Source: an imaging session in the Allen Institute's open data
# A motor cortex neuron that earned water without improving with practice

For twenty minutes, one neuron in a mouse's motor cortex controlled a water spout. Experiments of this kind usually show the chosen cell growing more active as the animal learns. This cell did not, yet it won water on about two thirds of trials, helped by a lenient rule.

Its bursts came mostly while the imaged tissue was displaced by a micrometre or two, a likely sign that the mouse was moving or bracing its body. About half of the bursts followed a burst in one particular neighbour, which also tended to lead in a few minutes recorded before the task. When the presumed movement became rarer late in the session, so did the rewards. One reading is that the task called up an existing motor pattern at useful moments. That reading rests on 22 cells in one mouse on one day.

## The circuit and the experiment

In layer 2/3 of primary motor cortex, excitatory neurons contact one another, receive input from sensory cortex and thalamus, and drive the deeper cells that send commands to the brainstem and spinal cord. It is normally hard to say what any one of these neurons contributes to behaviour. A brain-computer interface fixes the answer by making a single cell, the conditioned neuron, the only route to reward.

The mouse was a seven-month-old female whose excitatory neurons made the calcium indicator GCaMP6s. A two-photon microscope followed 22 hand-picked cells about 19 times a second across a field 0.8 mm wide, 125 µm deep near the top of layer 2/3. About five minutes of activity without the task came first, followed by 89 complete trials. The mouse's earlier training is not documented here.

On each trial the spout withdrew and a tone sounded. The spout then crept closer on its own, and stepped faster the further the conditioned neuron's fluorescence rose above a threshold. If it made eleven steps, about 6 mm, within ten seconds, a lick released water. After every trial the rig signalled for one to three seconds of blue light; whether any came on is unknown. The next trial waited until the conditioned neuron had been quiet for half a second.

Activity is given as the percentage rise above a cell's resting fluorescence. A burst means a calcium transient that at least doubled it, which probably reflects several spikes or more. No pupil, eye or limb measurements were available.

## The conditioned neuron was well timed but did not improve

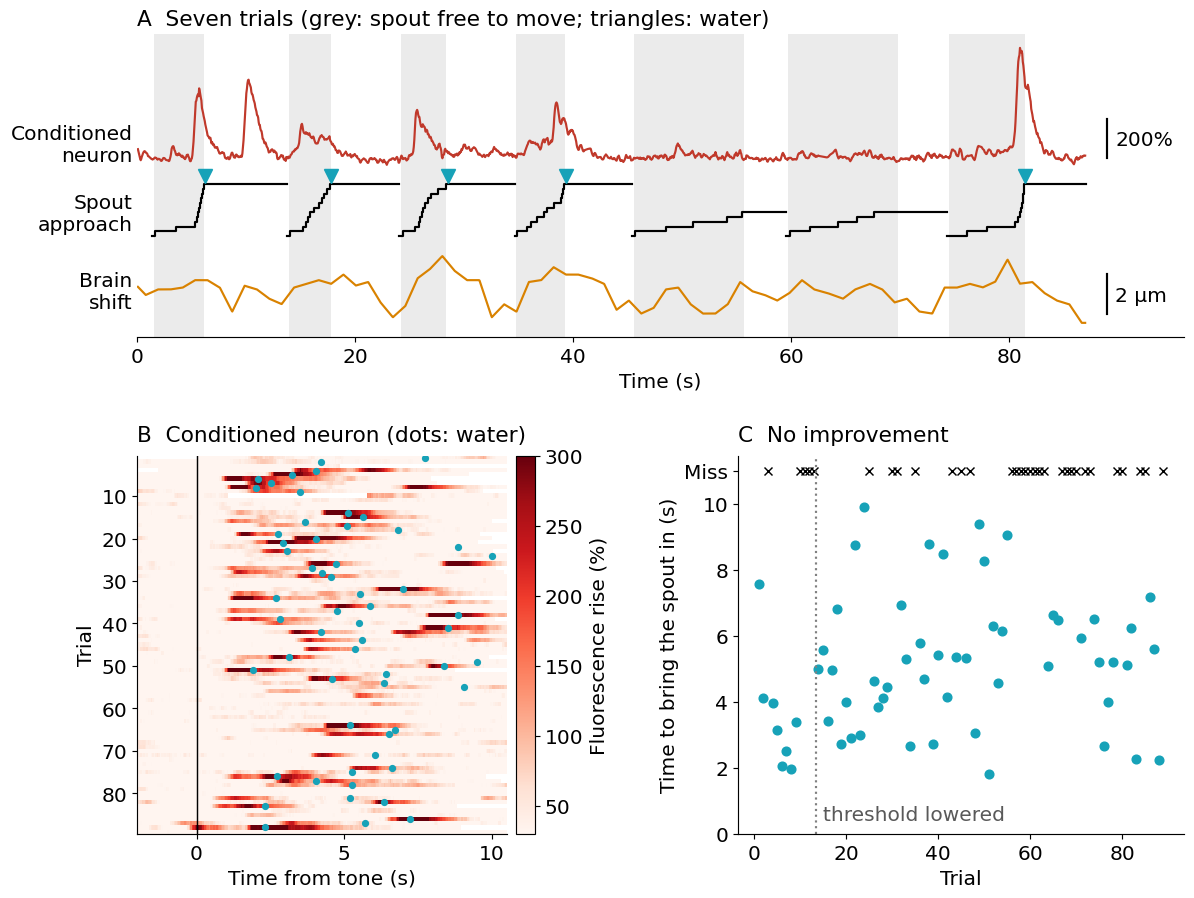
**Its bursts fell mainly within trials.** The conditioned neuron produced 68 bursts during the task. A typical one rose to 260% in half a second and lost half its height in the following second. One burst was usually enough to bring the spout in: 50 of the 58 successful trials contained a burst, against 3 of the 31 misses.

The cell burst 6.1 times a minute in the five seconds after the tone, and 1.6 times a minute between trials. Those first five seconds filled 38% of the session but held 66% of all bursts. The rules create part of this contrast, because a burst usually ended a trial and the next one waited for quiet. Replayed under these rules without regard to the tone, about half the bursts fell in that window, still reliably fewer (p < 0.01).

This was no reflex to the sound. The first burst came a median of 3.0 s after the tone, with the middle half of delays between 1.2 and 4.3 s, and no burst began much sooner than half a second. The overall rate of 3.5 bursts a minute was not reliably above the 2.5 seen before the task. The tone seems to start a state, lasting seconds, in which a burst becomes likely.

**Its activity did not grow with practice.** Across 78 sessions of this task, Daie and colleagues (2026, preprint) found that the conditioned neuron's activity rose 2.2-fold on average by trial 40. Here its mean activity in the first five seconds was 47% over trials 1 to 20 and 40% over trials 21 to 40. Those two blocks yielded 15 and 16 rewards. Bursts shrank somewhat over the session, from a median of 330% in the first 13 trials to 240% in the last 34. Well-timed bursts were already present on every trial from the fourth to the ninth, so any gain probably came within the first three trials or on earlier days.

One possible reason is that the task asked little. The apparatus supplied about four of the eleven steps for free, one at the start and one roughly every three seconds, even when the cell never crossed its threshold. Eight rewards came from modest rises with no burst at all. In a simulation of the spout that reproduced 87 of the 89 outcomes, the cell's real activity succeeded on 69% of trials, and the same activity shifted to random times still succeeded on 60%. Good timing also raised the share of trials won within five seconds from 22% to 33%. A circuit that is paid this often regardless of timing may have little pressure to change. The brief activity recorded before the task, however, would have won only about a third of trials.

The rule was also eased along the way. Resting fluorescence across the cells fell by about a quarter in the first two and a half minutes, which pulled the conditioned neuron away from its threshold. The cause could be optical, or a change in blood vessels, which can strongly affect two-photon signals (Yogesh and colleagues, 2025). After four misses in a row the threshold was lowered. Without that change, the same activity would have won about 27 of the remaining 76 trials instead of 50.

## One neighbour fired first, even before the task

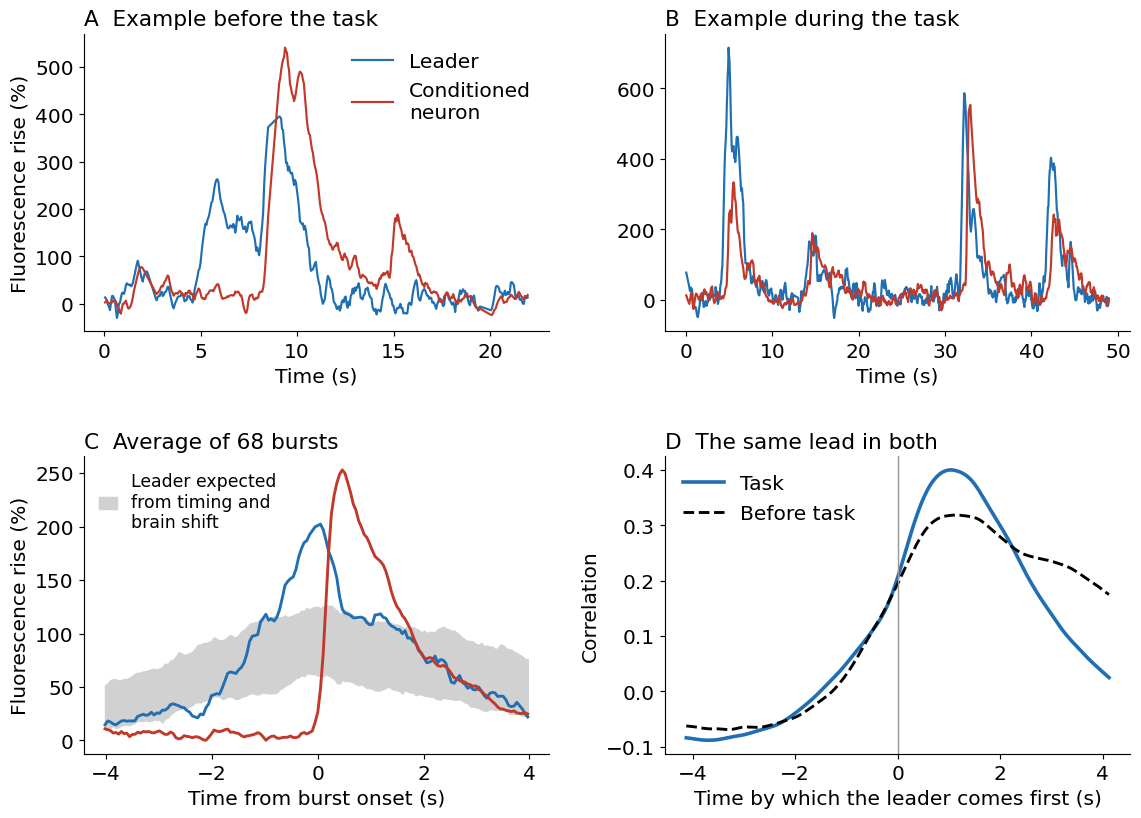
**A leader cell preceded the conditioned neuron by up to about a second.** Most pairs of cells in this sample were nearly independent, with a median correlation of 0.03. One cell stood out. It began a burst in the two seconds before 37 of the conditioned neuron's 68 bursts, a median of 0.7 s ahead. The two cells' signals matched best, with a correlation of 0.40, when the leader's was taken 1.0 s earlier.

Two cells that both favour the same part of a trial will often fire near each other. But at comparison moments from other trials, matched for time since the tone and for brain displacement, the leader had just fired in only 31% of cases, against 54% before real bursts (p < 0.001). None of the other 20 cells passed this test. The delay, and the many bursts that each cell made alone, rule out one neuron recorded twice.

The same order appeared before the task. With no trials running, the correlation peaked at 0.32 with the leader 1.1 s ahead. This estimate rests on just 13 bursts, and it was clear in only one of the two recordings made before the task (0.43 and 0.18). Another cell showed a similarly strong link then, at a four-second delay, which did not recur. The leader's link is more credible because its direction and delay repeated in the task, although training on earlier days could have built it.

Evidence that reward strengthened the link is mixed. The peak correlation rose from 0.31 in the first half of the task to 0.54 in the second. Yet the leader preceded 18 of the first 34 bursts and 19 of the last 34.

A lead this long is far too slow for one synapse, and only 38% of the leader's 101 bursts were followed by a burst in the conditioned neuron. The two cells more probably belong to successive phases of one action, driven by a wider network that does not always complete the sequence.

## The bursts went with a presumed movement

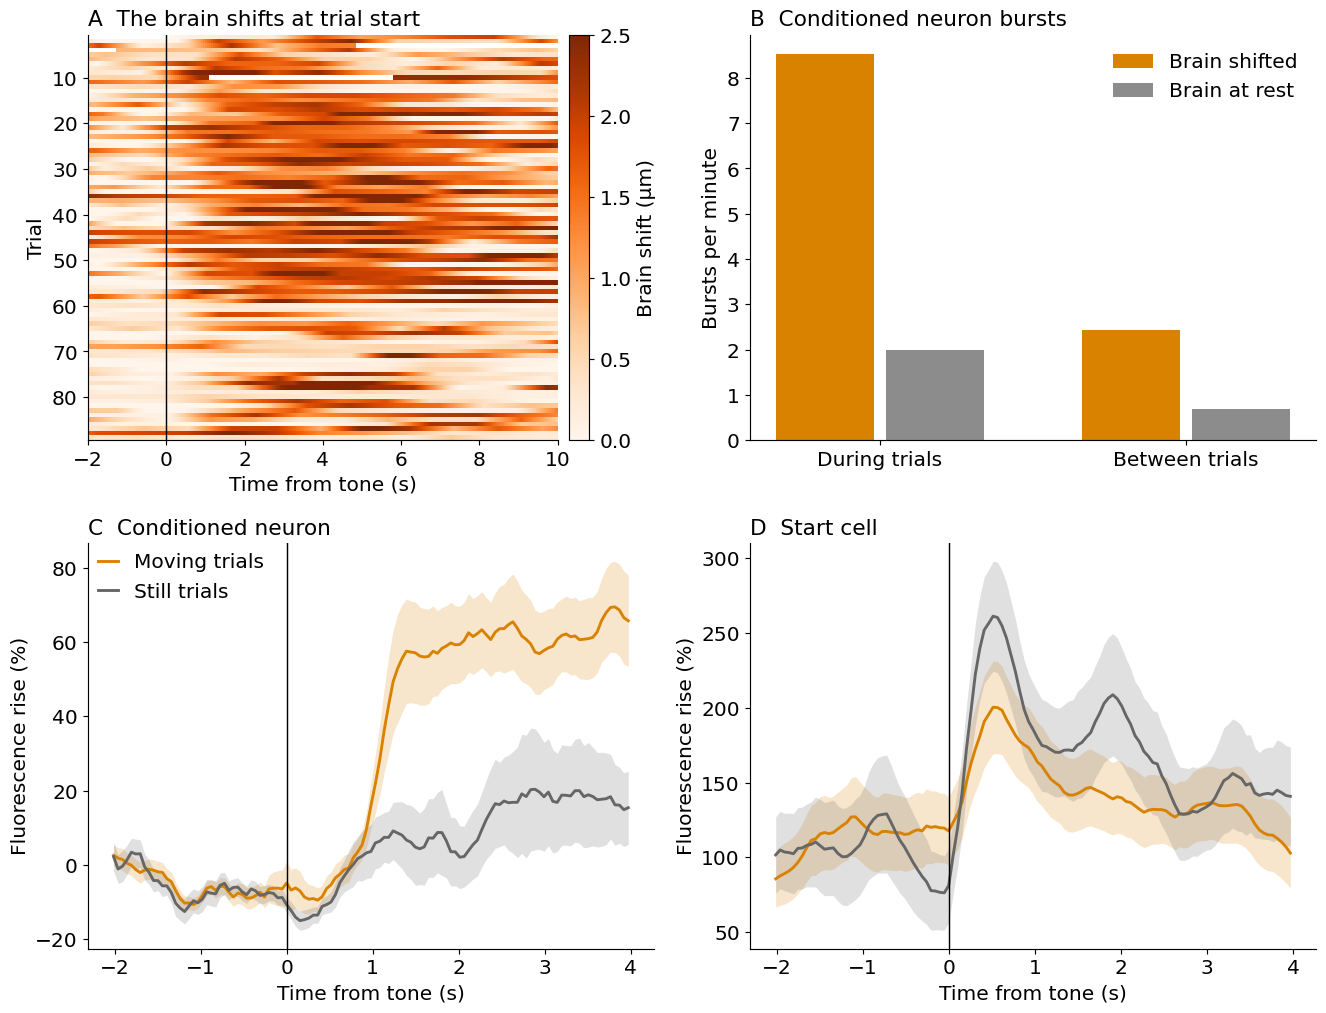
**The conditioned neuron burst four times as often while the brain was displaced.** The tissue, measured about once a second, alternated between two positions, one near rest and one about 1.7 µm away. It was displaced by more than a micrometre for 47% of the task, against 1% and 4% of the two earlier recordings. The shift typically developed in the first second or two after the tone, peaked as water arrived, and relaxed over the next four seconds. Body movements shift the brain in head-fixed mice, so a movement or held posture is the likely cause. Licking probably contributed, but which muscles were involved is unknown.

Within trials, the conditioned neuron burst 8.5 times a minute with the brain displaced and 2.0 times with it at rest. Between trials the rates were 2.4 and 0.7. The leader also followed the displacement (correlation 0.40, against 0.34 for the conditioned neuron). It tracked the much smaller shifts in both recordings before the task, whereas the conditioned neuron did so in only one. Large shifts were not required for a burst: 13 bursts in the task, and all those before it, began with the brain within a micrometre of rest.

Motion can fake a signal by sliding a cell in or out of the measured region, but that fits poorly here. The displacement was small compared with a cell body. It was already present a full second before 63% of bursts. The bursts had the fast rise and slow decay of calcium, and they remained after the signal shared by all cells was removed.

On average the shift began together with the leader's burst, about a second ahead of the conditioned neuron, and the two gave similar warning of its bursts in held-out trials. On a scale where 0.5 is chance and 1 is perfect, trial timing alone scored 0.66. Adding the last measured displacement raised this to 0.72, adding the leader instead gave 0.75, and both together gave 0.76. This overlap fits a shared movement-related drive, which could be a motor command, sensory feedback from the body, or the arousal that accompanies effort.

**Late in the session, the trial's start still reached the cortex but less often led to action.** Success fell from 43 of the first 55 trials to 15 of the last 34, including a run of eight misses. Trials with a prompt displacement fell in step, from about three quarters to about two fifths. Over the whole session, these moving trials succeeded 80% of the time and still trials 42%, although part of that gap reflects their different places in the session. From one to four seconds after the tone, the conditioned neuron averaged 58% on moving trials and 13% on still ones. The leader averaged 101% and 16%.

The most active cell in the sample behaved differently. This start cell rose within about 0.2 s of the tone, whether in answer to the sound or to the spout's withdrawal. Its response was 96 percentage points on still trials and 52 on moving trials, a difference within chance. In the first second it averaged about 190% both early and late in the session, while its activity just before the tone fell from 150% to 80%.

The mouse also kept taking the water, making 26 licks per reward late in the session against 27 earlier. So the weak link probably lay between detecting a trial and making an effort for it. A plausible guess is that fading thirst or fatigue raised the barrier to moving.

## Other cells marked the approach and the drink

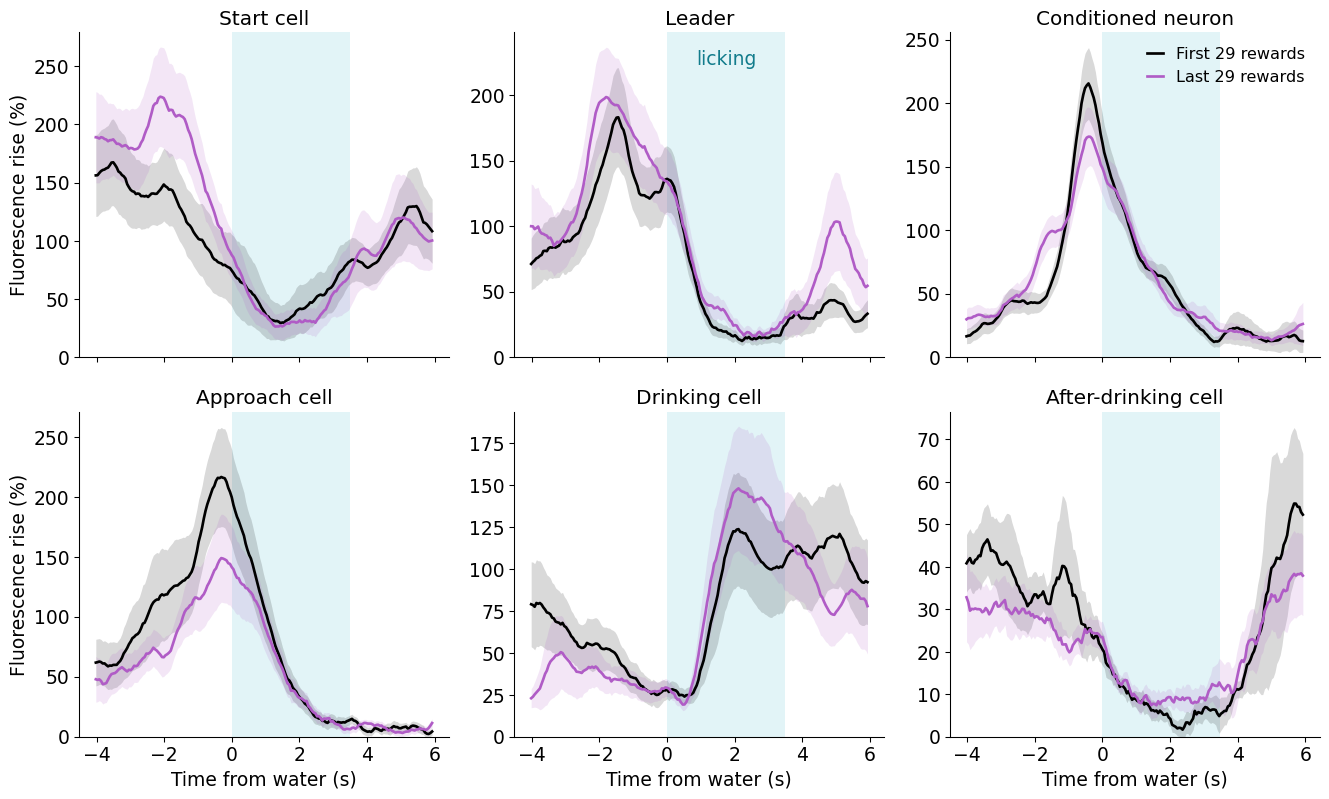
**One cell followed the spout's approach.** Aligned to the water, several cells peaked in order: the leader 1.5 s beforehand, the conditioned neuron at 0.4 s, and an approach cell at 0.3 s. The conditioned neuron's place is guaranteed by the task, because its bursts cause the reward.

The approach cell looks like a partner of the conditioned neuron in this average, but single trials separate them. It was no more likely to burst just after the conditioned neuron than at matched moments. It was strongly active before the eight slow rewards won without a burst, at 251%, against 109% before the other rewards.

It followed the spout instead, averaging 35% during the first four steps and 163% from the seventh onward. Four, five and six seconds into a trial, it was more active when the spout was closer, even allowing for brain displacement (correlations near 0.4). No such relation was detectable earlier, when the spout was seldom near. In the published design, a pole on the spout lets the whiskers sense its approach, so this cell could carry the feedback that learning would require. It could equally reflect reaching for the spout: the tongue touched it before full arrival on 41 of the 58 successful trials, and the cell also burst before the task.

**Drinking quietened most cells and recruited one.** Licking ran at about 7 per second and typically lasted 3.5 s. Between 0.3 and 2.5 s after the water, bursts in the 21 unconditioned cells fell from 2.4 to 1.1 per cell per minute. Without the one strongly excited cell, the fall was from 2.5 to 0.6. Twelve of the 22 cells never began a burst in this window across all 58 rewards. The end of a trial was not enough to cause this, since the rate after a miss stayed at 2.7 for those same 20 cells.

The exception, a drinking cell, went from 1.7 bursts a minute during trials to 11.3 after water. It began about a second after delivery and responded clearly to 24 of the 58 rewards. It stayed nearly silent during six bouts of licking that brought no water. Those bouts were few and shorter, but they suggest that it follows swallowing, taste or reward more than tongue movement, although it too burst before the task.

An after-drinking cell came last. None of its 35 bursts began within three seconds of water, and 24 began three to eight seconds afterwards. This overlaps the blue-light signal, but that signal followed misses too. Just before the next trial the cell averaged 27% following a reward and 0% following a miss. It thus depended on what had just happened and may mark a return to resting posture.

The quiet period could reflect a change of input as the mouse switched to drinking, local inhibition, or both. Inhibitory cells were not visible here. In other work, pyramidal cells in motor cortex lost their response to a reward as it became familiar, while two classes of interneuron responded more reliably (Lee and colleagues, 2022). The scarcity of reward-excited cells here fits that picture, although the start cell began to quieten before the water came.

## Stable roles and a quiet majority

**Seven cells had a clear role, and six of them kept it.** At face value, 17 of the 22 cells changed with some phase of the trial. Much of this was a signal common to them all, which rose about 8 percentage points at trial start and fell about 14 after water. It probably comes from the surrounding mesh of axons and dendrites, with some contribution from motion or blood flow.

Seven cells changed reliably both with and without that shared signal. The six named above had similar time courses in the two halves of the session, with correlations of 0.74 to 0.93. The seventh was active during trials and silent during drinking, and its time course was less stable (0.27).

The other 15 were alive but sparse, bursting 0.4 to 2.3 times a minute. Pooled together, their rate halved during drinking, but none showed an equally firm preference of its own. They may serve actions this task never called for, or fire too rarely to reveal a preference in twenty minutes. Because the cells were picked by hand, these proportions need not hold for the layer as a whole.

## What this session suggests

The measurements show a conditioned neuron whose bursts were timed to trials from the first minute or so, went with a displacement of the brain, and often followed a neighbour that had also tended to lead it before the task. They show no gain with practice. Other work shows that this task can increase a chosen cell's activity and alter local connections within motor cortex.

The guess that joins the two is that such change is needed only when existing behaviour falls short. Here a familiar movement may have recruited the right cell often enough, and free steps and a lowered threshold did the rest. If so, preventing the movement should weaken the bursts of both the leader and the conditioned neuron, and a stricter rule should bring out the learning that this session lacked.

